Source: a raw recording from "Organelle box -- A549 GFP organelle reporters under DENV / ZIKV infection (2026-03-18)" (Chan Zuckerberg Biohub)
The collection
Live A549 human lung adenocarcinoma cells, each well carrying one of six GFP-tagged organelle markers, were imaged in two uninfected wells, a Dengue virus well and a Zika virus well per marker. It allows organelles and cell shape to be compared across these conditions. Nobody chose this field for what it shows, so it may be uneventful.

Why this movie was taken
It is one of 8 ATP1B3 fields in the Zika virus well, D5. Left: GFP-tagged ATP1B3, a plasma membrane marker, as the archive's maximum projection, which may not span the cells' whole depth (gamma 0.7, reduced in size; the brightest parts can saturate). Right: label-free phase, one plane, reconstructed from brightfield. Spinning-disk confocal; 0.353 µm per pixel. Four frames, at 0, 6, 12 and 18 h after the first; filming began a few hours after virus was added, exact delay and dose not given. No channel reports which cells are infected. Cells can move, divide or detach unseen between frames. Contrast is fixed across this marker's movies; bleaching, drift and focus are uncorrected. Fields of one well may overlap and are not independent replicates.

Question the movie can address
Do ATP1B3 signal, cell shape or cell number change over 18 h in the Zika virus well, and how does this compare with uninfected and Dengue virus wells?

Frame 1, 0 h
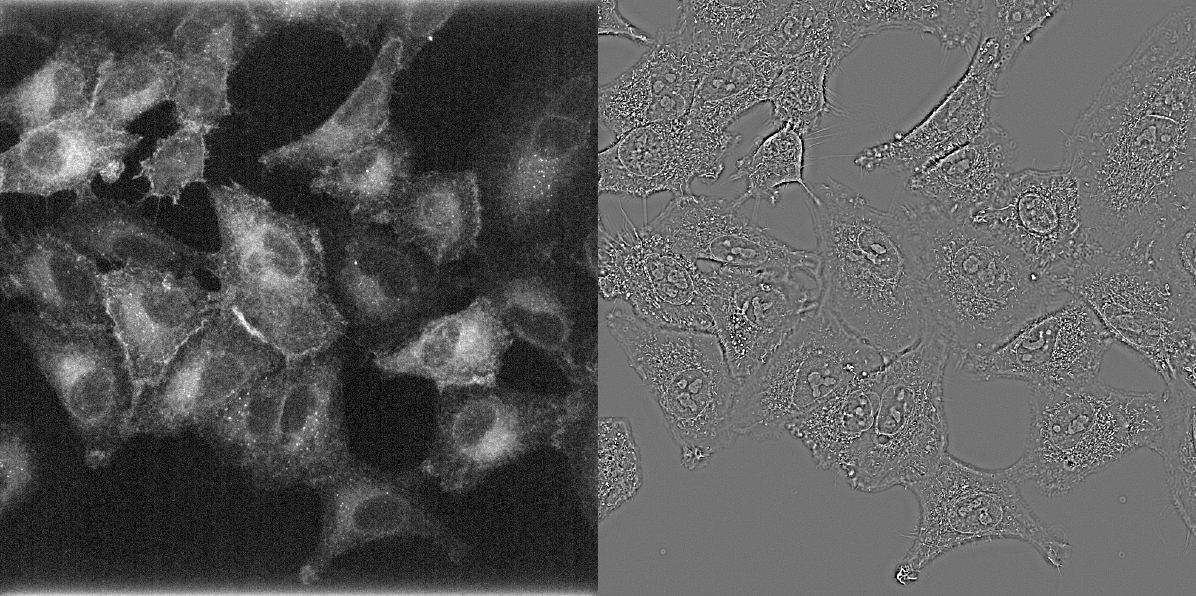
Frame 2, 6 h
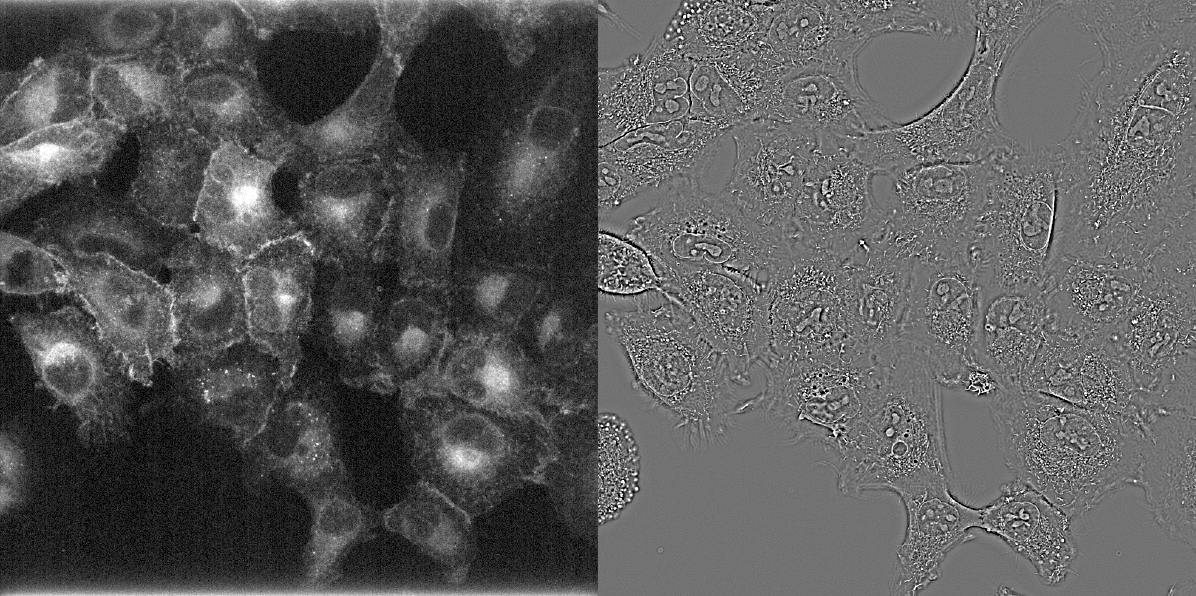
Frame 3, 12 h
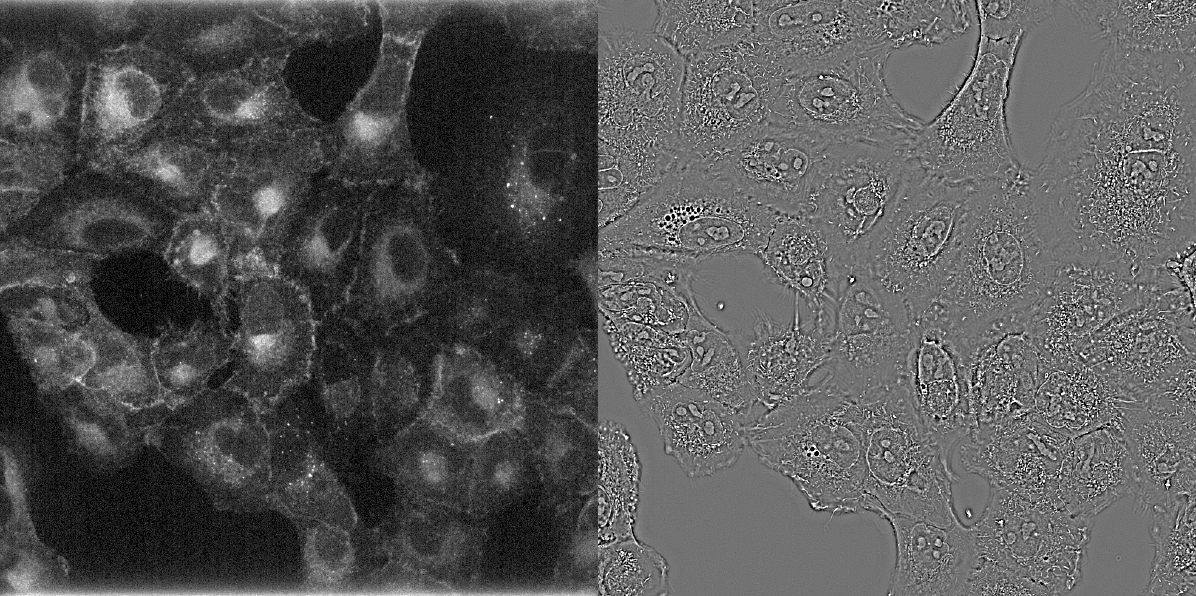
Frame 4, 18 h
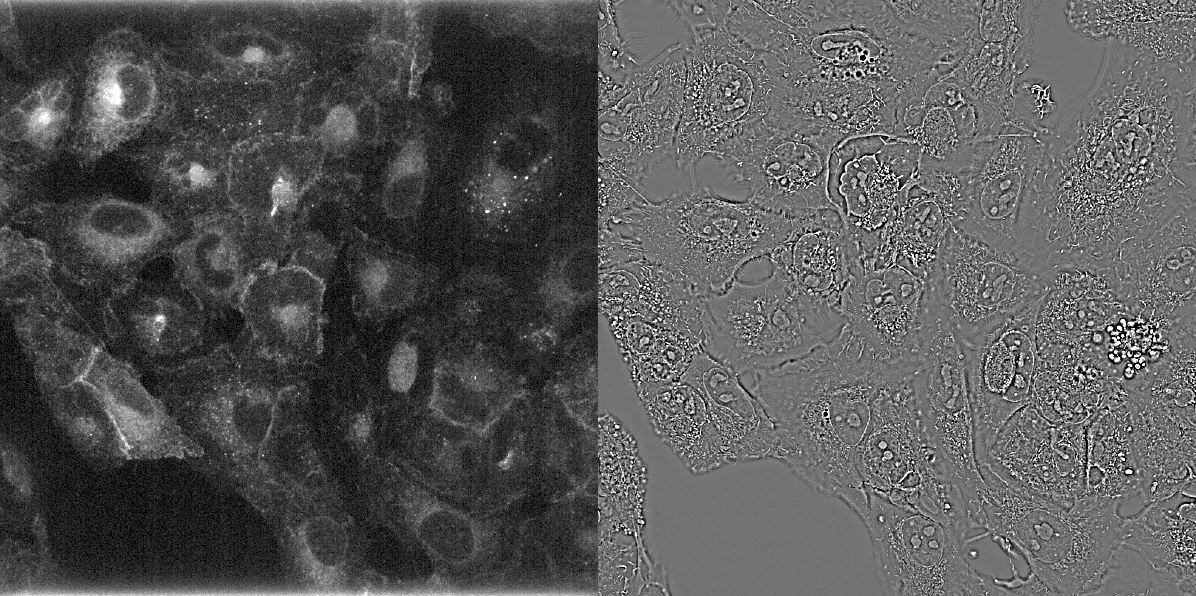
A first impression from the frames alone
ATP1B3 gathers from a broad haze into a compact juxtanuclear patch within six hours and stays there. Seen: at 0 h most cells hold a diffuse perinuclear crescent. By 6 h many hold a discrete patch, several inside a granular mass that notches the nucleus, and patches remain at 12 h. The notes report that uninfected fields mostly keep crescents, and that another Zika field and partly a Dengue field also show patches. Established: flaviviruses remodel ER next to the nucleus, and the pump travels through ER and Golgi. Inference: a cargo that normally leaves for the surface may be collected with remodelled ER/Golgi early in infection, which would make ATP1B3 a live proxy for compartment assembly. Golgi compaction in freshly divided or crowded cells is the main rival.

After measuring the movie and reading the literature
Pump protein gathers beside nuclei in Zika well
In two fields of one Zika-virus well, but hardly at all in three uninfected fields, a tagged sodium-pump subunit went within six hours from a broad haze to a compact patch beside the nucleus in about a third of the cells sampled; what the patch is made of, and whether those cells are infected, was not tested.

Four tests this finding needs could not be run: a viral label in each cell, ER and Golgi labels, a second Zika well, and reliable tracking across 6 h gaps. What follows concerns two fields of one Zika well.

ATP1B3 is a sodium-pump subunit, made in the ER, passed through the Golgi and used at the cell surface (established knowledge). Much of its signal here is intracellular.

Seen: at 0 h the conditions match. From 6 h, I scored a strict compact patch beside the nucleus in 31 of 84 shuffled Zika crops, 1 of 108 uninfected crops and 3 of 42 Dengue crops, over two non-overlapping sets. I had seen the sheets first and cells recur between frames. Automatic contrast agrees: the main field rises from 1.87 to 2.25, 2.27 and 2.75, the second Zika field from 1.73 to 2.22-2.42, and uninfected fields stay at 1.70-2.07. Small, bright patches number 80 of 157 in Zika, 13 of 169 uninfected and 23 of 83 Dengue.

Not everything agrees. Zika and uninfected frames separate fully in two of four further settings. One uninfected field has bright peaks almost as often as Zika at 18 h, though broader ones. Dengue patches shrink as much as Zika's without a significant contrast rise. By eye, patches in the main field become fewer after 6 h. The core brightens slightly, then dims, while the surround falls by more than a third, so later contrast is partly loss of surround. Nuclear notching was seen but not counted, and phase texture does not mark patches.

Crowding, saturation, bleaching and focus do not account for the change. The maximum projection cannot exclude a thicker perinuclear zone.

Inferred, about 60%: the patch is the known Zika viroplasm carrying the pump's intracellular pool. Published work shows ER condensing beside a bean-shaped nucleus, with Dengue slower, and live ER concentration into 50-300 µm2 bodies. Size and virus difference fit. Shape does not help: the published form is mostly toroidal, but hollow patches are no commoner here in Zika. Onset may also be early. A Golgi change is the main rival; published GM130 disperses, but in other cells at 48 h.

The record reports nothing on this. The compartment is known; left as new is only this marker, for which searches returned no relocation report. Whether ATP1B3 is specifically retained is untested. Staining ATP1B3 with dsRNA, calnexin and GM130, beside another surface cargo, would decide.

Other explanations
1. Golgi or centrosomal compaction, or slowed Golgi export, in infected or stressed cells (about 28%). For: position, small bright cores, no excess of hollow patches, shrinkage in Dengue too. Against: GM130 is reported to expand or disperse in DENV/ZIKV infection, but in BHK-21, Vero E6 and mosquito cells at 48 h. Test needed: GM130 and ER stains.
2. Projection, cell height or well effect (about 8%). For: the maximum projection may miss depth and cannot tell a thicker perinuclear zone from concentration; one Zika well. Against: wells match at 0 h; fine-detail focus score is similar (at 6 h Zika 0.156, 0.134; uninfected 0.133-0.144) and does not fall later. Not excluded.
3. Crowding or recent division (about 4%). Against: where cover >0.8, Zika 2.48 (n = 91) v uninfected 1.76 (n = 88). For: some patches sit in apparent sister cells.
4. Loss of surround unmasking a fixed core: contributes at 12-18 h. Against it alone: baseline-subtracted area shrinks, 92 to 74 µm2 by 6 h with core slightly up.
5. Bleaching or saturation (<1%): uninfected signal nearly stable, saturation at most 0.1% in Zika movies.

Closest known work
Nearest: PMC8699624 (opened in passages): ZIKV condenses dispersed ER into a compact toroidal or spherical viroplasm beside a bean-shaped nucleus in SNB19 cells (23% of infected cells at 12 h, 79% at 24 h), Golgi and centrosome close by, DENV2 slower. Same: one compact juxtanuclear body, virus difference. Differs: ER and viral labels, other cells, mostly toroidal; passages read do not mention ATP1B3.
PMC10754076 (opened): live ER marker in HeLa concentrates in perinuclear compartments, 50-300 µm2, rising from 16 h; DENV too. Differs: ER-retained marker.
PMC5915449 (opened in passages): perinuclear ZIKV factories from 12 h in Vero 76, DENV-2 spread evenly. Differs: virus stained, not the pump.
PMC8648732 (opened in passages): GM130 expands/disperses with DENV/ZIKV.
PMC7363852 (opened in passages): ouabain and digoxin block ZIKV replication through the Na,K-ATPase; passages returned show no pump localisation in infected cells.
PMC11915877, PMC13517270: abstracts only.
Left as new: the marker, GFP-ATP1B3 in A549; searches returned no report of its relocation in flavivirus infection.

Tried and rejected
Contrast-peak detector: per unit area at 6-18 h Zika 28-36, uninfected 3-18, but Dengue 23-34 overlaps Zika and it catches cell edges.
Ratio >1.8 with area <150 µm2: poor separation (UN2_6 0.57-0.76 v Zika 0.72-0.88).
Toroid test: hollow patches not enriched (15/157 Zika, 7/83 Dengue, 26/169 uninfected); my earlier use of hollow patches as support is withdrawn.
Phase texture: no distinction.
Dengue contrast v uninfected at 6-18 h: p = 0.19; by eye in the second set 1/24 v 1/54, p = 0.52.
Tracking: one plausible lower-right cell goes crescent, patch, two daughters with patches; identity unproven.

